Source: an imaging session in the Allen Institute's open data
# Deep visual cortex meets eight new pictures: rest matters more than exposure

A mouse saw eight photographs for the first time and then saw each of them more than 500 times in an hour. By the end, the deep excitatory neurons of her primary visual cortex answered their preferred pictures at 43% of their starting strength. That looks like novelty wearing off, but most of it was the mouse settling down to rest with her eye half shut. Whenever she ran again, the response came back.

That steady running response concealed a good deal of change. Over tens of minutes, some cells faded while others grew. Over seconds, some weakened as a picture repeated while others doubled. And three cells that had been almost silent through half an hour of running burst into activity late in the session, mostly when the mouse roused herself from rest.

## The circuit and the experiment

The recording followed 87 excitatory cells 375 µm below the surface, in a female mouse 137 days old, head-fixed on a running disc. The depth and the many large cell bodies suggest upper layer 5, near its border with layer 4. Layer 5 is a main output of the cortex. Its pyramidal cells combine input arriving near the cell body with input to a dendritic tuft near the surface, and send the result to other cortical areas and to structures below.

The cells carried the calcium indicator GCaMP6f, which brightens when they fire. Percentage brightening is the measure of activity here, and a cell counts as "active" when it is more than 15% above baseline. The surrounding mesh of axons and dendrites, the neuropil, also brightened, beginning within 0.1 s of each picture. Its light has been subtracted from the cells and is treated as a separate signal.

Pictures flashed for a quarter of a second, with half a second of gray between them. One picture repeated until another replaced it, and licking at the change earned water. About one flash in 25 was left out. Five minutes of gray screen came before and after the task, and ten showings of a short film ended the session.

The mouse had been trained on other pictures, and on this first day with new ones she soon gave up the task. She answered 5 of 8 scored changes in the first four minutes and 4 of the remaining 324. She ran almost continuously for 25 minutes, at about 33 cm/s, and then stood still for two thirds of the remaining time. This is therefore cortex viewing new pictures with almost no reward.

## 1. Cells are selective and largely independent

Thirty-eight cells (44%) responded clearly and selectively to the flashes, and these are called image-driven below. For 28 of them, no second picture evoked even half the response to the best one. They reached half their peak a median of 145 ms after the picture appeared. Most of the other 49 cells also distinguished the pictures, though more weakly or through suppression, and 23 of them responded reliably to the film.

Cells that preferred the same picture lay no closer together than chance would place them (162 against 163 µm). They also shared little of their variability. During running, flash-to-flash fluctuations correlated at 0.003 across all pairs, and at about 0.03 between two cells viewing a picture both preferred. Imaging noise and neuropil subtraction both lower these figures; with neuropil light left in, the average pair reaches 0.06.

Sharp tuning and weak correlation let a small population carry a lot of information. On flashes held out for testing, the 87 cells identified the picture 93 to 96% of the time during running, where chance is 12.5%. A high firing threshold and broad inhibition probably produce this sparseness, by letting only a well-matched picture through.

## 2. Rest halves the response, while an hour of exposure does less

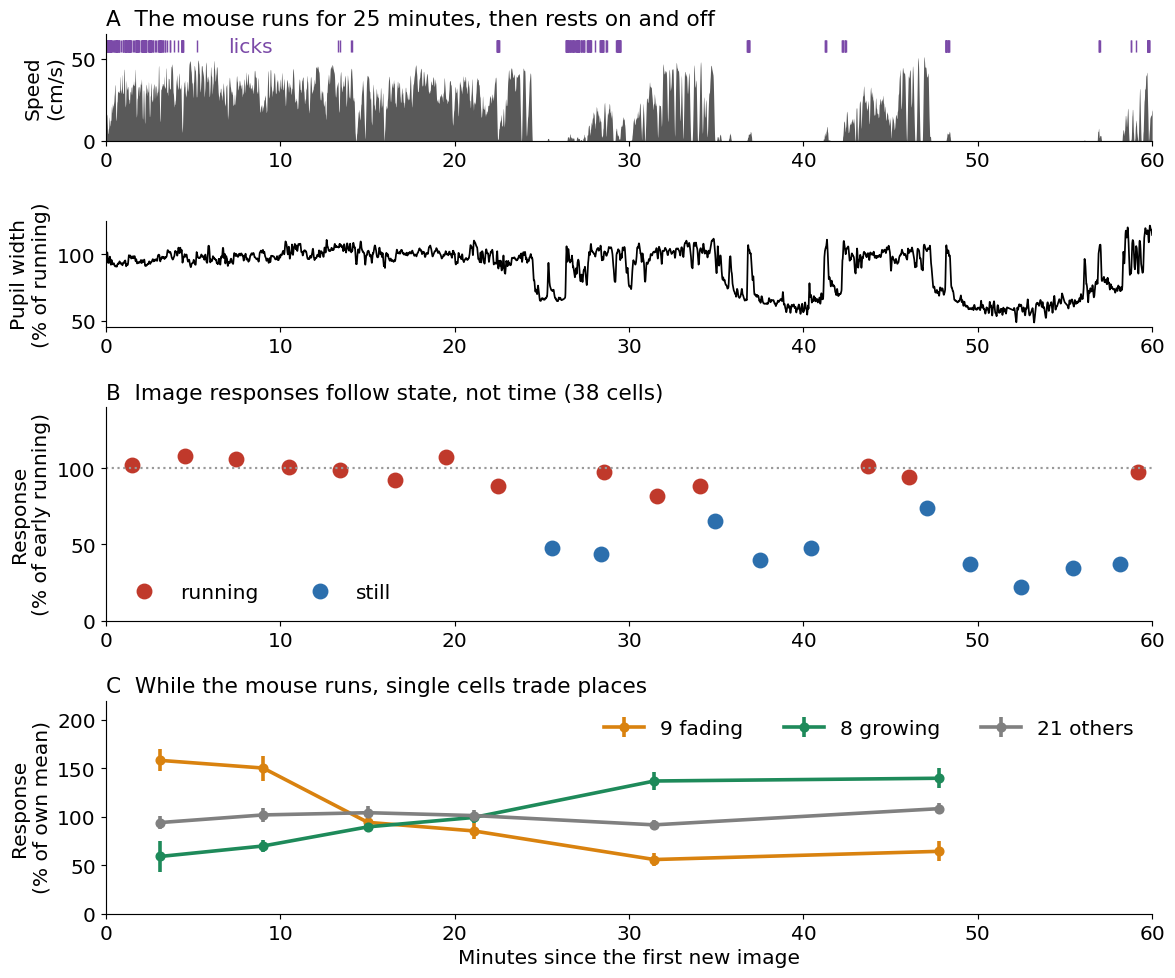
During the five minutes she spent running in the last 20, responses to preferred pictures were 99% of those in the first 20 (95% confidence interval 89 to 108%; panel B). Stillness cut them to 46% of the running level in the same part of the session, and 35 of the 38 cells were weaker. The picture could then be identified on only 65% of flashes.

Both movement and arousal seem to matter. In pauses with the pupil still wide, the cells kept 60% of their response. With the pupil constricted they kept 41%. The eyelids also narrowed during long rests, which probably explains part of the deepest loss. But with the eye open and pointing in its usual direction, stillness still reduced responses to between 50 and 60%.

What held up over time was the response to each cell's best picture. Averaged over all 87 cells and all eight pictures, the running response fell to 79% between the first and last 20 minutes, and the neuropil response to 90%. The steepest loss came early. Between the first five minutes and minutes 10 to 20, the cells lost about 30% and the neuropil 18%. The mouse gave up the task at about the same time, so either novelty or engagement could have been fading.

The neuropil was much less sensitive to state than the cell bodies, keeping 80% of its response at rest. A likely reason is that a modest loss of input becomes a large loss of output in cells that sit near threshold. Other work has established that running raises visual gain and recruits several classes of interneuron (Pakan et al., 2016, eLife). Changes in behavior are also known to contribute to apparent drift in visual responses (Sadeh and Clopath, 2022, eLife).

## 3. Under the steady average, cells trade places

Even during running, 17 of the 38 cells changed significantly over the hour (panel C above). Nine faded, ending at a median of 36% of their response in the first ten minutes. Eight grew, by a median factor of 2.3. Most of the fading cells, and half of the growing ones, were already changing before the mouse took her first rest.

The trends were reproducible. Estimates from alternate appearances of each picture agreed across cells, with a correlation of 0.6 to 0.8. Fifteen of the 17 trends survived allowance for speed, pupil size and gaze, although allowing for eyelid opening as well left at most half of the growing cells. Five pictures had both a fading and a growing cell, so the exchange was not a matter of some pictures losing out to others.

The code tolerated this turnover. A readout fitted to the first 15 minutes identified 93% of pictures during running in the next nine minutes, and still 90% after minute 40.

A slow shift of focus could contribute, since the imaged field also crept about 11 µm sideways. The growing cells became about 2% brighter at baseline, the two cells that dimmed most both faded, and across cells the change in brightness correlated with the trend (0.44). But the fading cells' median baseline hardly moved, and four of the nine produced transients after the task as large as any in its first ten minutes. The fading is therefore more secure than the growth.

In the upper layers, familiar pictures are known to evoke less excitatory activity than new ones (Garrett et al., 2020, eLife). The fading cells may be the start of that process. One guess is that their withdrawal reduces shared inhibition and lets other cells grow. Without a familiar picture for comparison, this session cannot separate learning from ordinary drift.

## 4. The neuropil marks a change of picture, but the cells disagree

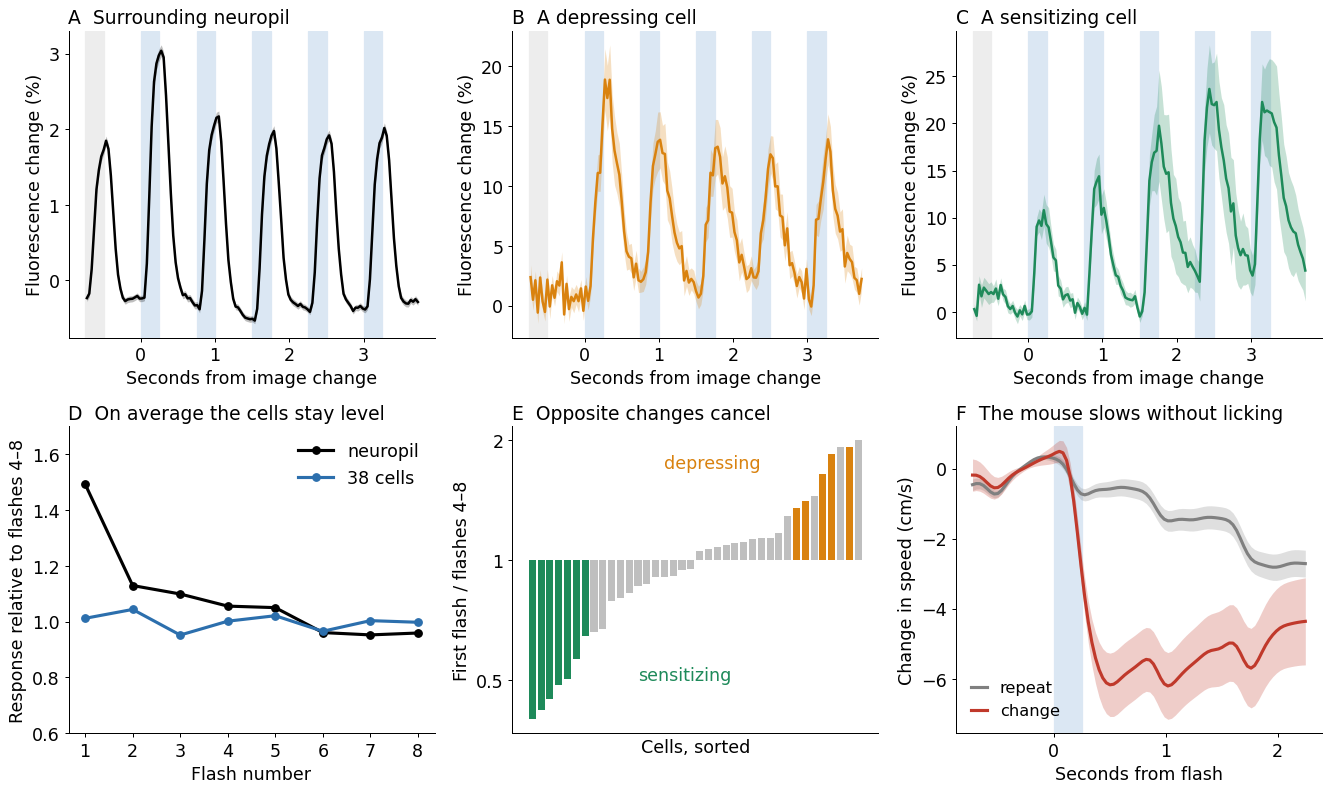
The neuropil responded 1.49 times as strongly to the first flash of a different picture as to flashes four to eight (panels A and D). Most of the excess was gone by the second flash. The ratio was nearly the same when the mouse stood still (1.47), so it did not depend on running.

For the image-driven cells, the ratio was about 1.3 for pictures they did not prefer, and only 1.01 for their preferred ones (confidence interval 0.94 to 1.07). That flat average combined opposite behaviors (panels B, C and E). Five cells depressed, with a first response about 1.65 times their later ones. Seven sensitized. They gave 50% of their eventual response on the first flash, 77% on the second and 89% on the third, taking about two seconds to reach full strength. Most remaining cells lay in between, and a cell's place in this order was consistent between separate halves of the trials (correlation 0.68).

Leftover calcium is an unlikely explanation for the build-up. After an omitted flash had given it time to clear, the sensitizing cells still responded at 81% of full strength. The build-up may depend on state, since all seven showed it during running and only three did in the weaker responses at rest.

The exact population ratio is less secure than the split between cells. It rises to about 1.2 if neuropil light is left in and each response is measured from the preceding trough. The Allen Institute's standard estimates of firing give 1.7 to 2.0, probably in part because their fast-moving baseline shrinks sustained responses.

Pyramidal cells in layer 2/3 show a similar split when viewing gratings. There, parvalbumin interneurons drive depression and a subset of somatostatin interneurons drives sensitization (Heintz et al., 2022, Nature Communications). This session suggests that the split extends to deep cells and natural pictures. A plausible mechanism is that a change brings a surge of both excitation and inhibition. Cells dominated by the excitation fire most at once, and cells dominated by the inhibition emerge as the surge subsides. The output would then contain one signal for a picture's arrival and another for its persistence.

## 5. The mouse still registers changes she does not report

On 154 changes that came while she was running and drew no lick, the mouse slowed by an average of 5.8 cm/s from about 32 cm/s (panel F above). Slowing was under way a quarter of a second after the picture appeared. Ordinary repeats were followed by a drop of only 0.7 cm/s, and omitted flashes by 1.3 cm/s.

The reaction did not wear off. It measured 5.7, 5.4 and 6.4 cm/s in three successive parts of the session. It did depend on the incoming picture, ranging from almost nothing for one to 14 cm/s for another.

Her misses therefore cannot all be failures to see the change. The slowing could be an orienting reflex, or a remnant of a trained habit of stopping to lick. The three pictures that slowed her most also gave the largest neuropil change signals during running (correlation about 0.8 across the eight). For any one picture, however, a larger signal did not predict more slowing, so cortex and behavior may simply both follow the most conspicuous changes.

## 6. Three cells come alive in late bouts of movement

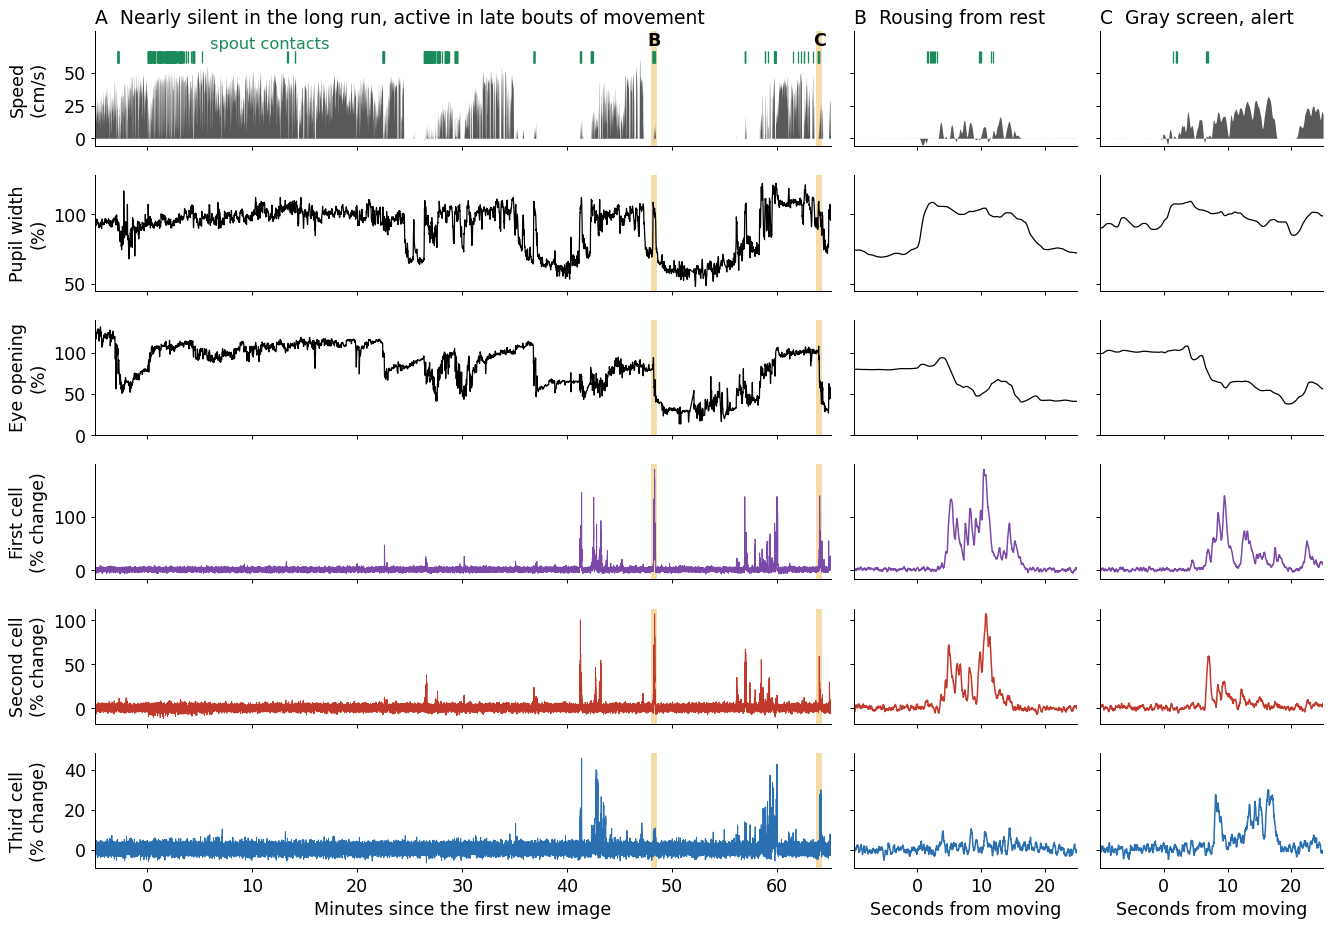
Three cells, 130 to 180 µm apart, were active for at most 0.1% of the time during the long opening run. They were almost as quiet at rest. But when the mouse moved within a minute of resting with a small pupil, they were active 21%, 11% and 5% of the time. Nearly all of this came from minute 41 onward, after her first rest lasting several minutes. Earlier rousings gave 3% or less, and later ones about 40%, 22% and 9%. The strongest cell brightened by nearly 190%. Once she had been alert for more than two minutes, their activity fell back to a few percent or less.

Arousal alone does not account for this, because the pupil was about as wide during the opening run. Slow walking early in the session did not recruit them either. In panel B, two of the cells began firing about three seconds after the pupil started to widen and continued for more than ten seconds. Yet they needed neither the pictures nor a preceding rest. All three fired on the gray screen when the mouse, alert for five minutes, moved off after a brief pause (panel C). In both episodes she touched the spout, and her eye narrowed as the cells fired.

Their signals were only weakly related to displacement of the brain (correlations below 0.15 in size) and were barely shared with their nearest neighbors. Two of the three rose and fell closely together (correlation 0.63), and the third followed more loosely.

A handful of episodes cannot show what drives these cells. One guess is a surge of noradrenaline or acetylcholine that is largest after a lull. A particular movement such as grooming, or its visual consequences, is at least as plausible, although squinting earlier in the session barely recruited them.

## 7. A few cells dominate when the screen is blank

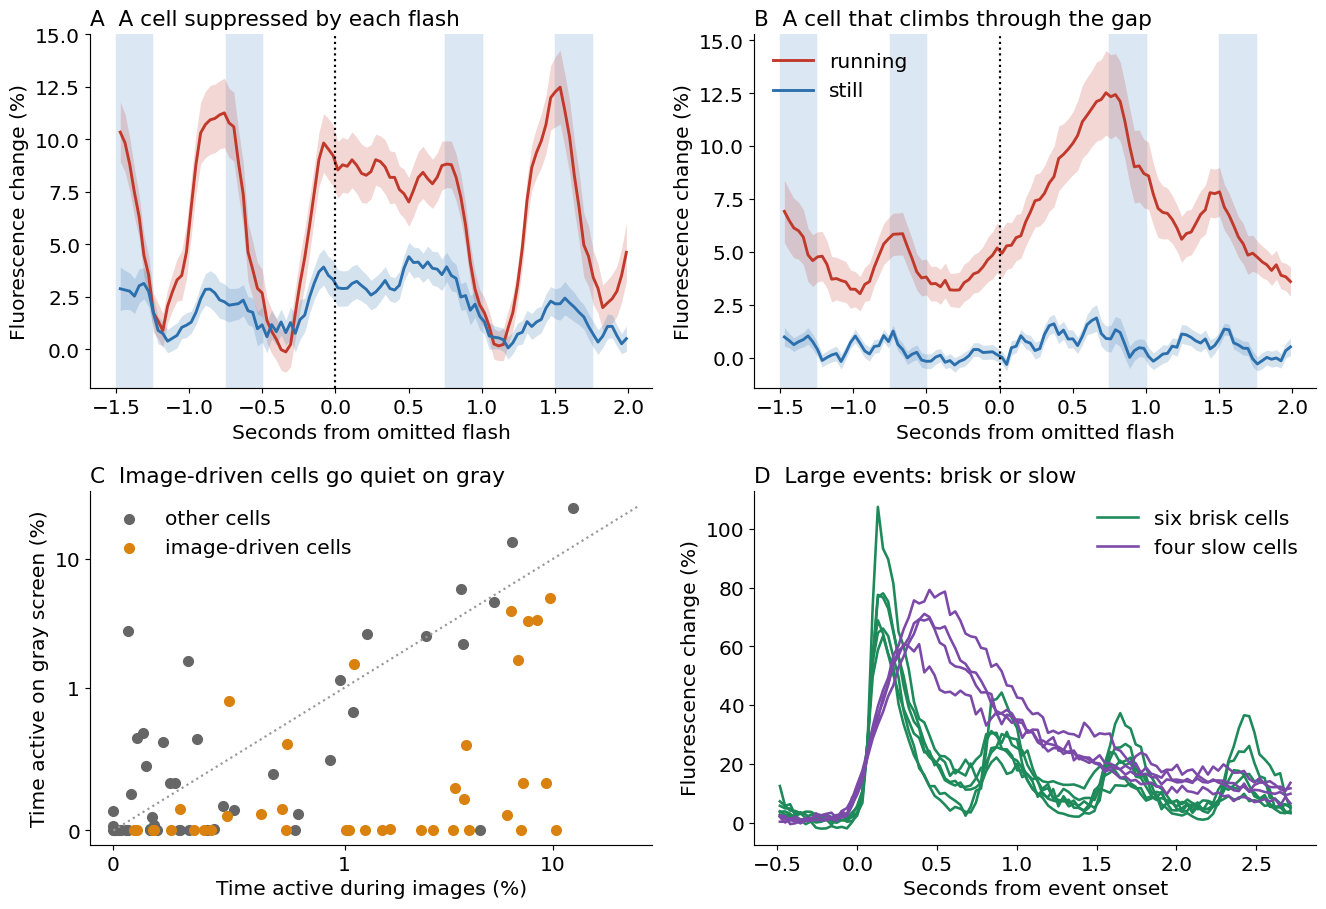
The image-driven cells went quiet on the gray screen. With the mouse running in both conditions, their active time fell from 3.0% to 0.6% (panel C). The other cells did not decline, going from 1.0% to 1.4%. Just five cells supplied 59% of all the active time on gray.

Spontaneous activity showed no sign of replaying the pictures. Cells with the same preference were no more correlated on gray than cells with different preferences (0.021 against 0.019). Pairs that fluctuated together during the task did tend weakly to do so on gray (correlation across pairs 0.22), which suggests some stable shared input.

Omitted flashes drew no response from the population as a whole. The cell most active on gray was suppressed by every flash, recovered in each gap and simply stayed on when a flash was missing (panel A). Six cells rose above their usual gap level during omissions, but only one rose by much (panel B). During running it climbed to 11%, against 3% in an ordinary gap. This smooth ramp is an average of occasional events, since the cell became active in only about a quarter of those omissions. At rest it barely responded.

That cell also changed over the session. Its omission signal tripled between the first and second 12 minutes. On the gray screen it was active for 0.8% of running time before the task and 31% afterwards, at similar speeds though with a wider pupil.

Its climb began before the missing flash was due, and it fired readily on a steady gray screen, where no flash was imminent. Release from picture-driven inhibition, combined with excitation related to running, could explain this without any prediction of the next flash.

## 8. Four large cells produce slow, solitary events

Four cells, 16 to 19 µm across, produced large events with a distinctive shape (panel D above). These rose over about a quarter of a second and stayed above half height for 0.8 to 0.9 s. Events of similar height in six briskly responding cells of similar size rose in 0.13 s and lasted 0.3 s. A few other cells were intermediate.

Each slow cell produced 48 to 75 large events in the session, typically 40 to 50 s apart. The events were just as long on the gray screen, so successive flashes were not stretching them. They were also solitary: pairs of these cells fired within half a second of each other nine times, against about seven expected by chance. All four were among the eight cells most active on gray, and one was the cell that climbed during omissions.

Small events in the same cells lasted only about 0.4 s, which argues against a merely sluggish indicator. The large ones probably reflect bursts lasting a few hundred milliseconds. Layer 5 pyramidal cells in this area have active dendrites, and modeling based on recordings from them shows that coincident input to tuft and base can trigger bursts (Shai et al., 2015, PLoS Computational Biology). Dendritic calcium spikes are thus a reasonable guess, although neither dendrites nor voltage were recorded here.

## What this session adds

In this one mouse, the deep cortical response to a new picture depended more on whether she was running than on how often she had seen it. The overall response dropped early, but the running response to preferred pictures held across the hour. Individual cells meanwhile weakened or strengthened, over seconds and over tens of minutes. Alongside the cells that reported the picture, a few others were most active in its absence or as the animal stirred. Whether these roles correspond to cell types with different targets is a question the recording leaves open.

